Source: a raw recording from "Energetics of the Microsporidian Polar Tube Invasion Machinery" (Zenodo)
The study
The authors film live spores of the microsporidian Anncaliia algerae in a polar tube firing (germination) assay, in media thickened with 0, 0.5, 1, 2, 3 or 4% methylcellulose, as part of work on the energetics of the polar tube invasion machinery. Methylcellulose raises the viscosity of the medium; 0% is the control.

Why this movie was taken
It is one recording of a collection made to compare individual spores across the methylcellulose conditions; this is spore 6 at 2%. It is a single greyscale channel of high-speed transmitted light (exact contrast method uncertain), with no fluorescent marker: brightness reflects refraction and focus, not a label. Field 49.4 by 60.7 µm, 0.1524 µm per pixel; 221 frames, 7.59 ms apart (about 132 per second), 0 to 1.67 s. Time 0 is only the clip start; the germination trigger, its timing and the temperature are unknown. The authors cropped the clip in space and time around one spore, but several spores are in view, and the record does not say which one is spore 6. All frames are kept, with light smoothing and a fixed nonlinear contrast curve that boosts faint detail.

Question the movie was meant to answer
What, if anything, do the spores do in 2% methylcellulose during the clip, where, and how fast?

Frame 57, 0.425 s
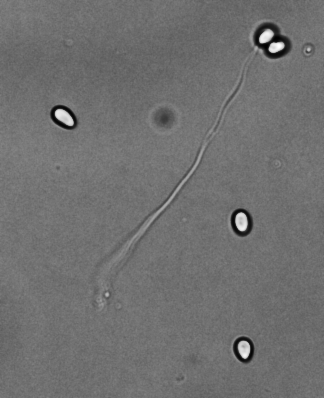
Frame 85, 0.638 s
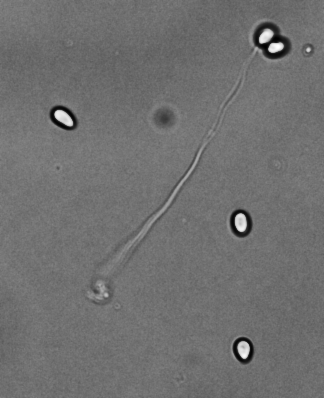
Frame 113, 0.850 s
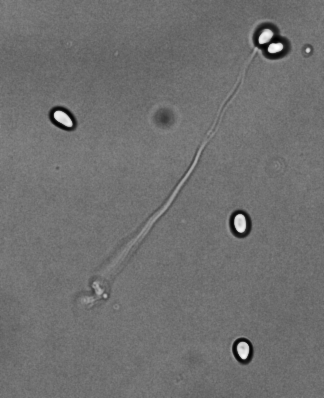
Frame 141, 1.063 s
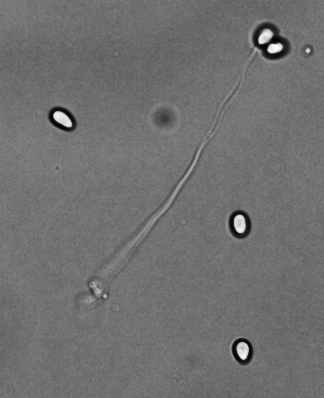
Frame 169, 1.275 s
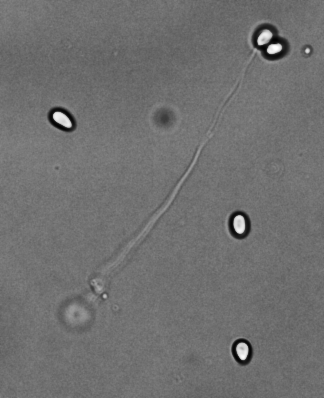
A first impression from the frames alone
Near-stall of about 0.8 s followed by an abrupt burst, with no visible renewed advance of the shaft. The visible tip stops after about 0.45 s. The far end then only rearranges, with a side arm growing at about 10 µm/s, before a 3-4 µm body appears within about 15 ms at 1.222-1.237 s. A machine that had simply run out of pressure should not end with a burst. The sequence suggests energy is held until something gives way, such as the last tube everting, an opening at the tip or a plug released. A static phase before cargo release is known in this species. What is notable here is the slow distal activity during the pause and the suddenness of release. Slow unseen extension in depth could instead account for the whole delay.

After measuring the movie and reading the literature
Parasite tube slows, then cargo pops out
After its injection tube shoots out, this parasite spends about 0.8 s with little forward movement before a round body, probably its cell contents, swells at the far end over about 50 ms, a pause and release already described for this species and also seen here in one spore without thickener.

Two decisive tests could not be run: there is no depth stack to show whether the tube extends out of plane during the pause, and nothing here reports pressure or a tip opening. The cause of release is therefore untested.

What is seen in this spore is real. Fast growth runs from about 0.15 s to 0.42-0.46 s, then the visible front stops. The end folds into a tangle, a side arm grows for about 0.15 s and then stays still in plane. At frames 161-162 a round body begins to appear beside it, 0.76-0.80 s after the stop. Its rise is 46 ms from 10% to 90%, not 15 ms. It brightens in place, mid-shaft contrast drops about 15 ms later, and a dark spot deepens in the firing spore while its neighbour is unchanged. This is most simply the contents leaving the tube.

Pause followed by clear release occurs in 3 of 6 movies: this one, a 0% control and 2% spore 3. The other three show the slow stage but no clear release. The control waits about 0.95 s, so thickener is not required in that spore; one control says nothing about dose.

Is energy held until something gives way? Mixed. In the control the distal tip still advances until cargo forms there, and here a faint defocused ring builds up before release. Both suggest continued tube addition. Against that, 2% spore 3 is nearly still for about 0.2 s before release, the 1% hook is still for about 0.4 s with no release in the clip, and the control arm's measured length does not grow from f147 to f177. A hold-and-release step is neither shown nor excluded.

Artefacts: these are single-plane images. Tube leaving focus can look like a stop, and folding can look like growth or shortening; this affects the arm measurements and the pause's apparent stillness. The fixed contrast curve and smoothing could alter apparent rise, but not create a body at the tube end. Single frames, not averages, show the jump; the faint ring relies on averaging 5-7 frames.

The phenomenon is already known. PMC7526891 described elongation, static phase and cargo emergence in this species, and pausing nuclei. The source paper repeats the phases and proposes buckling or cavitation/bubble formation for abrupt expulsion. What may be left is small: the tip is active during the 'static' phase in 5 of 6 movies, advancing visibly up to release in only 1 of 3.

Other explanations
1. Gate, plug or other hold-and-release step: about 35%, not excluded. For: 46 ms rise after a long delay; nearly still folded end before release in 2% spore 3 and still hook in 1% spore 3. Against: tip advance up to release in the control; slow defocused change before release in the main movie.
2. Slow eversion of the last segment fills the delay: about 25-30%. For and against as above.
3. Spore-wall buckling, cavitation or bubble formation drives late expulsion (source paper): about 35%, compatible with 1 or 2. For: dark spot in the firing spore deepens around release, neighbour flat. Against: most deepening follows release and goes on for about 0.4 s, so emptying or tilt would do; onset relative to release not resolved (a check window landed on the spore edge).
4. Body merely drifts into focus: under 5%. It brightens in place as the shaft fades; at 0% and 2% the object is seen enlarging at the distal end in focus.
5. Refocus, splice or dropped frames: under 3% in the main movie. The control and 2% spore 3 contain focus changes, so their brightness traces are weak.
6. Methylcellulose causes the pause: unlikely; one 0% spore pauses as long, but dose dependence is untested.

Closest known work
Nearest: PMC7526891 (opened). Same species and label-free high-speed assay; elongation, a static phase where length does not change, cargo emergence; about 1.6 s in total; time in phase II in S9C; hook-like distal end; waveform flattens on cargo emergence; nuclei pause in all seven movies. Left as possibly new: only that the tip is still active during the 'static' phase, and the release rise time; neither was described in the passages read.
PMC10942582 (opened): source paper, same phases plus buckling/cavitation account.
PMC10931468 (opened): Vairimorpha necatrix, same three phases; filled tubes wider, empty tubes narrower, which may fit the fading shaft.
PMC10229552 (opened): A. algerae end-terminal tube lacks PTP3; no kinetics found in the passages read.
PMC10865828 (opened): sporoplasm as a droplet at the tube end, likened to blowing soap bubbles; Nosema bombycis.

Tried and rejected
Region-wide frame differencing too noisy. Automatic rise for 2% spore 3 failed from focus change and drift; timing is from images. Control rise of 30 ms covers only the first droplet; images show enlargement to about frame 194. Control arm length is unreliable: skeleton 6.4-7.3 um at f57-69 and 9-9.6 um at f123-141 when merged with the shaft; 2.5 (f75), 4.3 (f117), 7.1 (f147), 6.7 (f177), 8.1 um (f183) otherwise, so about 6 um/s early but no length gain from f147 to f177, though the tip moved 7 px left. Focus changes in that clip may alter these lengths. Spore-spot onset landed on the spore edge and is not used. Control spore outline confounded by refocus. Proximal and distal shaft onsets too weak to give a direction of emptying.

